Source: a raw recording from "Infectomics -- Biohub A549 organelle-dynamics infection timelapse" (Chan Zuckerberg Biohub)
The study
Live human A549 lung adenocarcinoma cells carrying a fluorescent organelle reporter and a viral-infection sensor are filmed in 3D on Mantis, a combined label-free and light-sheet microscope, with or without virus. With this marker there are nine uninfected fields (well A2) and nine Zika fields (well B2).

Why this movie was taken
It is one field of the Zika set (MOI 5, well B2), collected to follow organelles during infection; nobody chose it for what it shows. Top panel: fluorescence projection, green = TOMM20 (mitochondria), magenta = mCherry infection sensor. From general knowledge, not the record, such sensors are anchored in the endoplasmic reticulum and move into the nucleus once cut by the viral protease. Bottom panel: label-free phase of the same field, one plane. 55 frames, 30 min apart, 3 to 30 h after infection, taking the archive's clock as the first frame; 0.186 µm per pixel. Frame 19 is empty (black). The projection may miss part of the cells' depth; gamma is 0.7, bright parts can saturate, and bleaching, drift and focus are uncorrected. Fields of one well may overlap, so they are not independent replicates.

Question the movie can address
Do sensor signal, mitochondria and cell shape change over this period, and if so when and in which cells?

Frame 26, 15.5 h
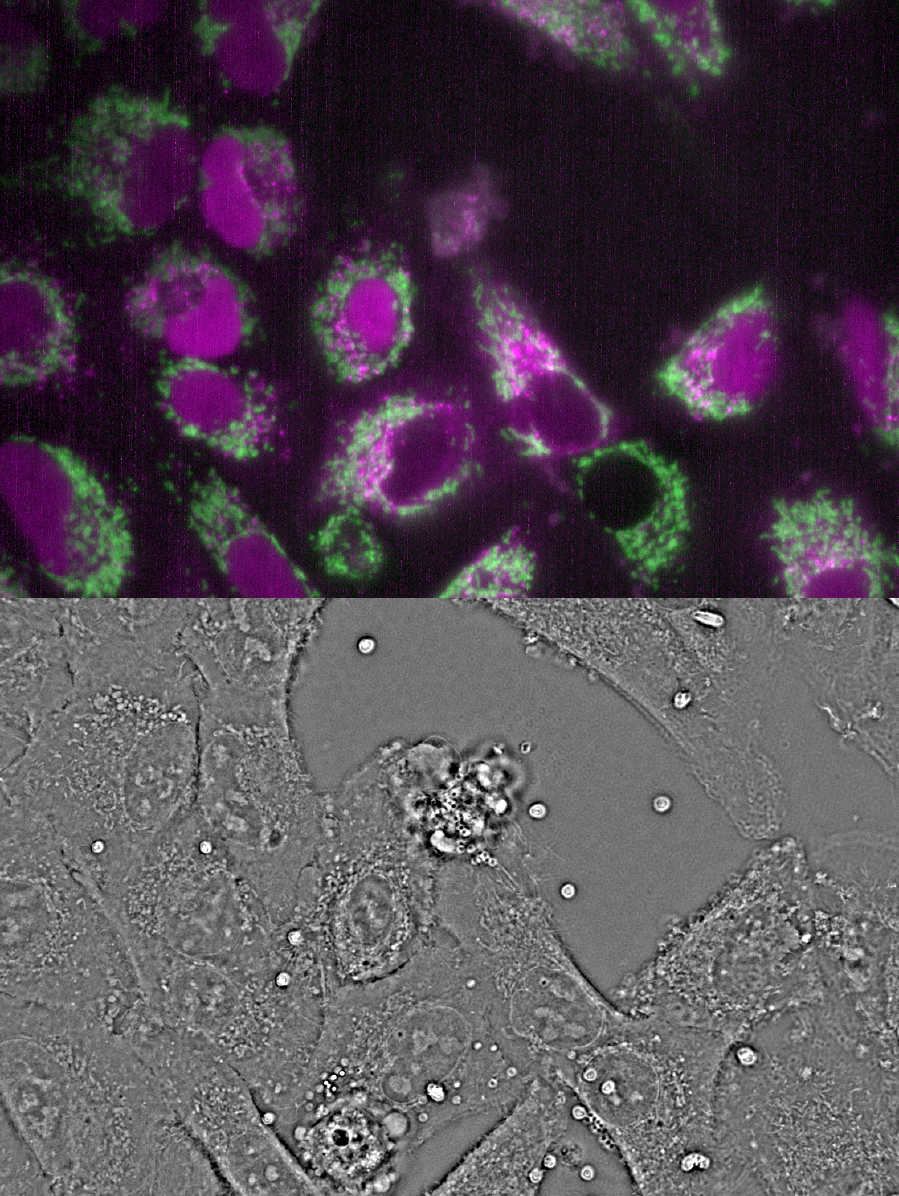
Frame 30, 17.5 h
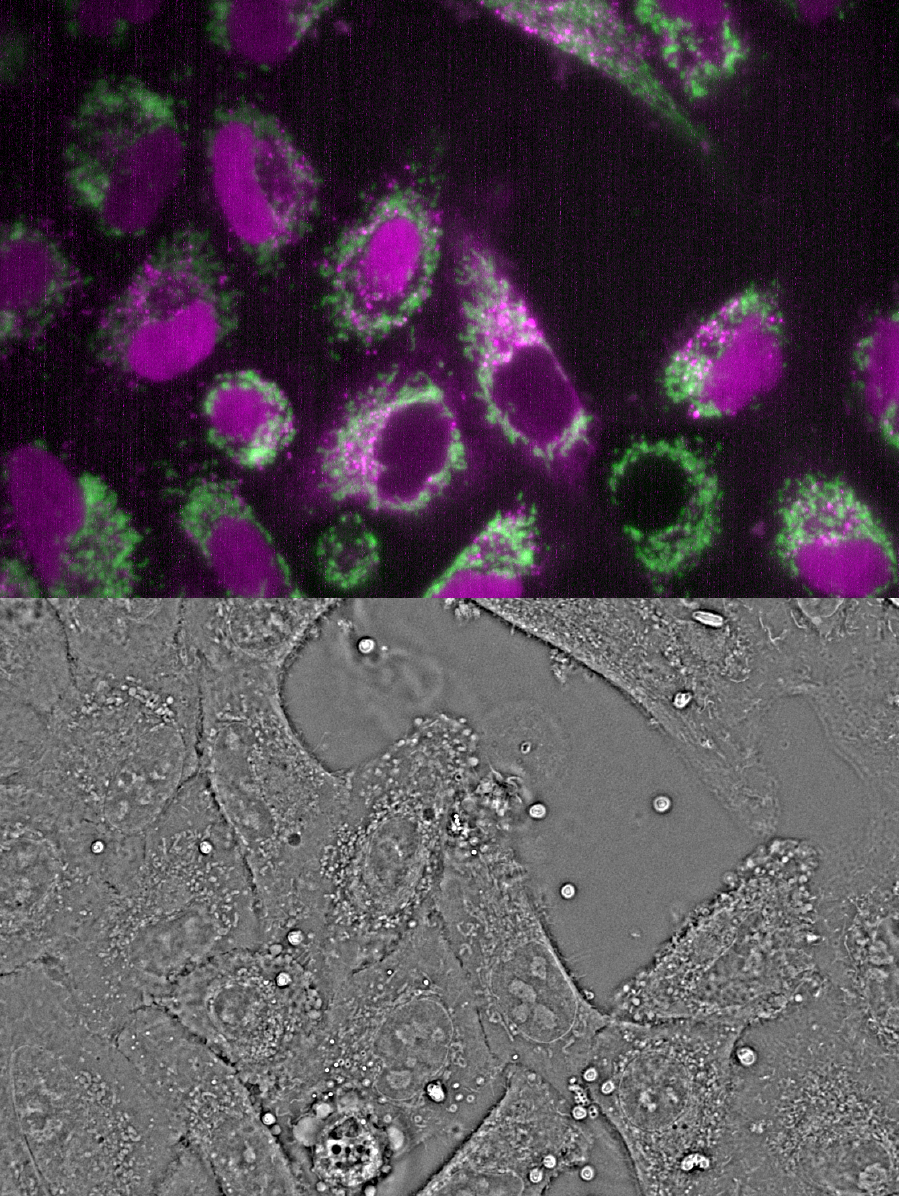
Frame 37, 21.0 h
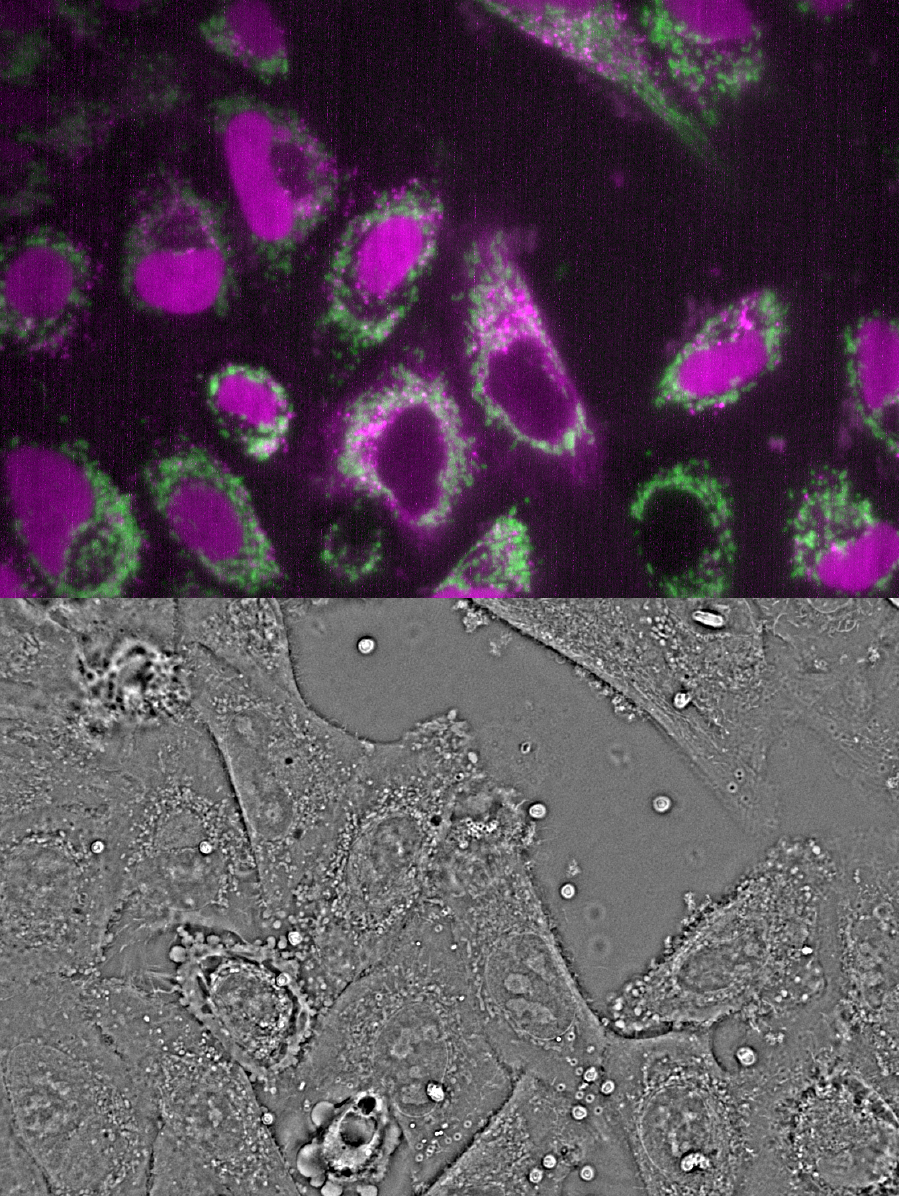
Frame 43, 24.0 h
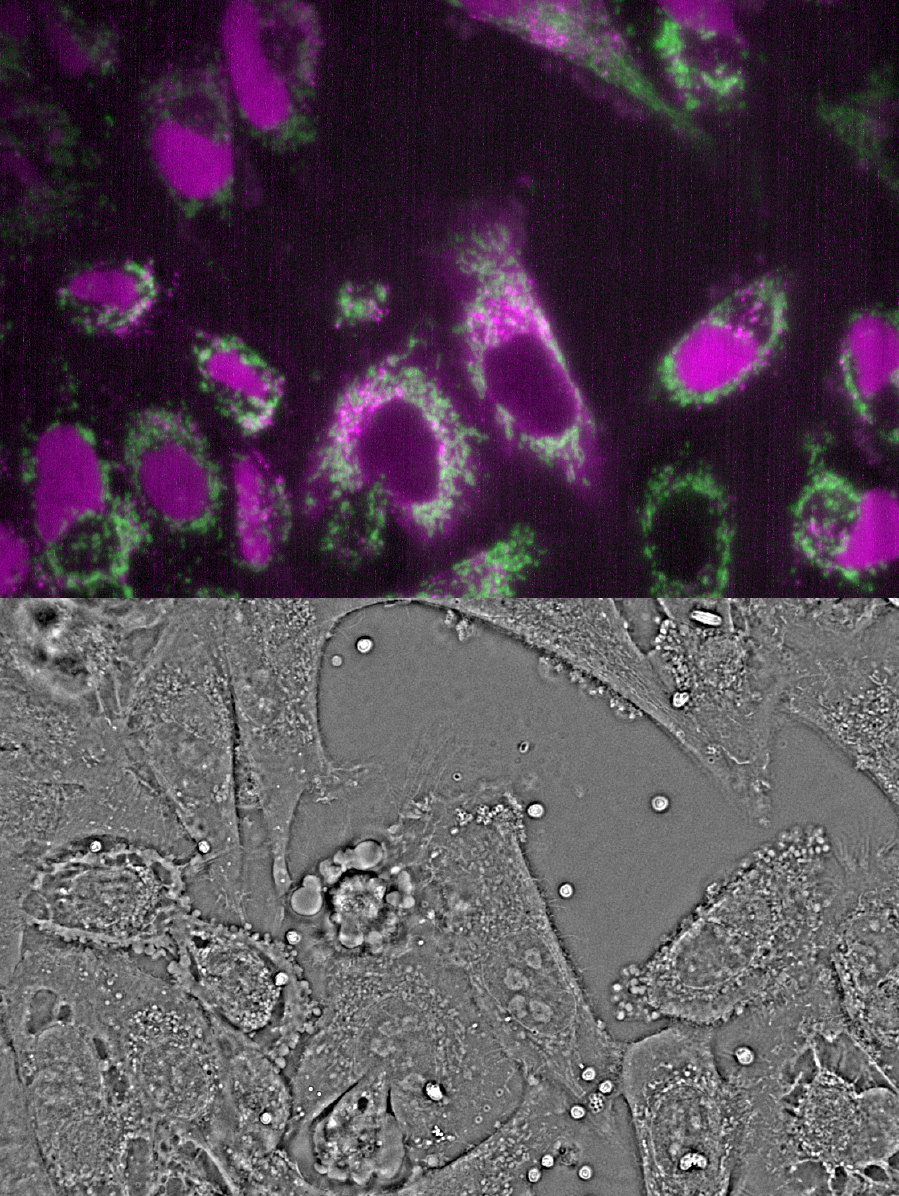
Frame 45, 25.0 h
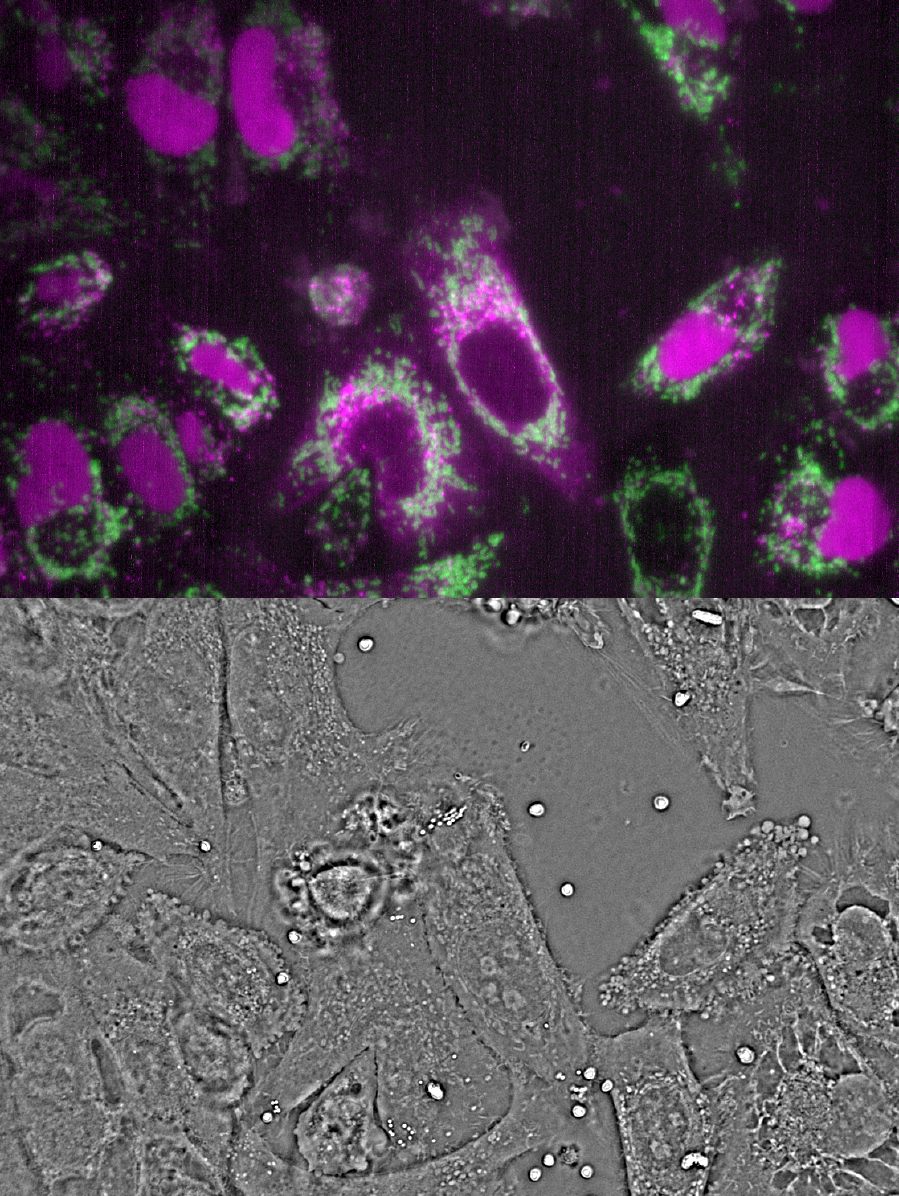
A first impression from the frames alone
The round zone denting the nucleus looks sensor-poor inside and appears hours after nuclear filling. Seen: nuclear sensor rises from about 8 h in the two sheet cells, but sharp indentations around a round zone are clear only from about 15.5 h. At 16-23 h the zone's centre looks darker than the nucleus and the surrounding cytoplasm, with sensor and mitochondria at its rim. Inference: protease activity becomes detectable before the compartment is large enough to bend the nucleus. The dark centre may mean that ER-tethered sensor there has been cleaved, or that viral membranes exclude it. In the sensor-excluding lineage the juxtanuclear region is instead bright with sensor, so a dark centre may separate a viral zone from an ordinary Golgi or ER cluster better than nuclear shape does.

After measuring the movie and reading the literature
Sensor-poor zone grows beside virus-sensor-filled, dented nuclei
In two of two measured cells of a Zika-treated culture, hours after a virus sensor began to fill the nucleus, a zone poor in mitochondria dented it and slowly became dimmer in sensor than its surroundings, which may be the known viral replication compartment, although no viral label was available to test this.

Three tests that would settle the meaning could not be run: no viral label, no ER marker and no uncleavable sensor were available, and darkness was not measured in matched control regions. What follows is a time order in two measured cells, with an inferred identity.

Zika builds its replication machinery in remodelled endoplasmic reticulum (ER) beside the nucleus. The movie carries a sensor thought to be ER-tethered until the viral protease cuts it (general knowledge, not the record) and a mitochondrial marker.

In 2 of 2 measured sheet cells the nucleus fills from about 8 h. A notch is visible by eye at 12.5-13.5 h in one and 13.5-14 h in the other, earlier than the first reader's 15.5 h, so the lag is 4-6 h. The region in the notch is already poor in mitochondria. Its sensor is not reliably dim at 13.5-16.5 h (centre to brightest shell 0.78-1.16), but 11 of 12 readings at 17.5-22.5 h are 0.80 or less. A cruder ratio gives 12 of 14 below 1. Absolute zone signal falls by 21.5 h while the nuclei are near their brightest. Phase shows a smooth oval there, so projection alone did not make the zone; but spilled nuclear light, blur at 22-23 h and bright rim puncta all affect its apparent darkness.

Four more cells of this field show late zones by eye, as do about three in the crops of each of two other Zika fields, all one well. Some sensor-filled cells show none, and several zones hold a bright focus or puncta. No zone was recognised in two uninfected fields; 60 of 87 control holes were inspected. Nuclear dents occur at 3 h and without infection, so a dent alone is weak evidence.

The best reading is the known perinuclear replication compartment: in the nearest paper opened, PMC10754076, Zika concentrates ER in patches of 50-300 µm2, rising from 16 h. ER markers are bright there, so a dim ER-tethered sensor may mean local cutting; exclusion from viral membranes would look the same. One cell with a sensor-bright, mitochondria-free centre early suggests that such zones could start at the Golgi or centrosome.

Early filling is expected: a dengue reporter reached the nucleus from about 8 h. The lag may thus reflect a cumulative sensor and a compartment that must grow to be visible. New, if it holds beyond two cells, is only the sensor-dim appearance and its late timing. Imaging in 3D with an ER marker, an uncleavable sensor and dsRNA staining would decide.

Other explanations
(a) Viral membranes exclude the sensor, untested. Would look identical. About 0.3.
(b) Relative darkness only: the rim has bright puncta (possibly lysosomal mCherry) and thick cytoplasm. For: the rim is punctate and the full-annulus ratio is weaker. Against: absolute zone signal also falls. About 0.2 as main cause.
(c) Projection, focus, bleaching or changing nuclear overlap. The projection may miss depth; blur affects 22-23 h and nuclear light spills into early discs, so part of the early fall may be reduced spill as the nucleus moves aside. Against: the drop is present by 21.5 h with bright nuclei, and phase shows the oval. About 0.1 as main cause.
(d) Ordinary Golgi/centrosome clearing. For: one cell in field_B_2_002001 had a mitochondria-free, sensor-bright centre at 8.5-10.5 h; some late zones keep a bright focus. Against: none found dark in controls. About 0.15 as sole identity of the zone.
(e) General stress or dying. Against: A keeps an intact nucleus with its zone to 30 h by eye. For: several zone-bearing cells die later. About 0.05.
Percentages for a-c concern the dim centre, d-e the identity of the zone.

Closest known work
Nearest opened: PMC10754076 (passages): live superresolution imaging of Zika-infected cells; ER concentrates in perinuclear main replication compartments, 50-300 µm2, rising from 16 h, with dsRNA, and NS2B and NS3 at ER clusters. Same: place, growth, approximate timing and size. Differs: the ER marker is BRIGHT there; passages read give no cleavage sensor, mitochondria, nuclear dent or lag from protease activity.
PMC9640912 (opened, passages): dengue reporter, ER-anchored cleavable nuclear signal plus ER marker; nuclear signal from about 8 h, rising with ER signal. Same: sensor principle, onset. Differs: dengue, U2OS; I saw no measure of reporter loss in a juxtanuclear compartment.
PMC13517270 (opened, passages): Zika compartment beside the nucleus and NS3-driven lookalike, fixed cells; no sensor lag seen.
PMC10766649 (abstract): SUN2 and cytoskeleton in flavivirus replication organelles. PMC8435300 (abstract): EM of Zika factories of deranged ER.
Recalled, not retrieved: Cortese et al. 2017, cytoskeletal cages and reshaped nuclei.
Left as possibly new: only the sensor-dim appearance and its order after filling, in 2 measured cells.

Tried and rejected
Nuclear solidity as a dent curve: rejected, masks leak into cytoplasm before frame 20 and around puncta later. Full-annulus zone/rim ratio: imperfect, rim includes dim cell edge and zone includes nuclear blur; its results are reported because they are weaker. Half-shell ratio: the shell maximum is biased upward, so values slightly below 1 mean little. Automatic hole count: 87 in 2 control movies against 73 in 3 Zika movies, so the count does not separate them; uninfected nuclei are holes too, and it served only for visual classification of 60 control and 37 Zika hits. Repeated frames: none; frame 19 black; saturation under 1% of pixels. That a dark centre separates viral zones from Golgi/ER clusters better than nuclear shape was not measured; nuclear dents at 3 h and in uninfected cells, by eye, are compatible with it.

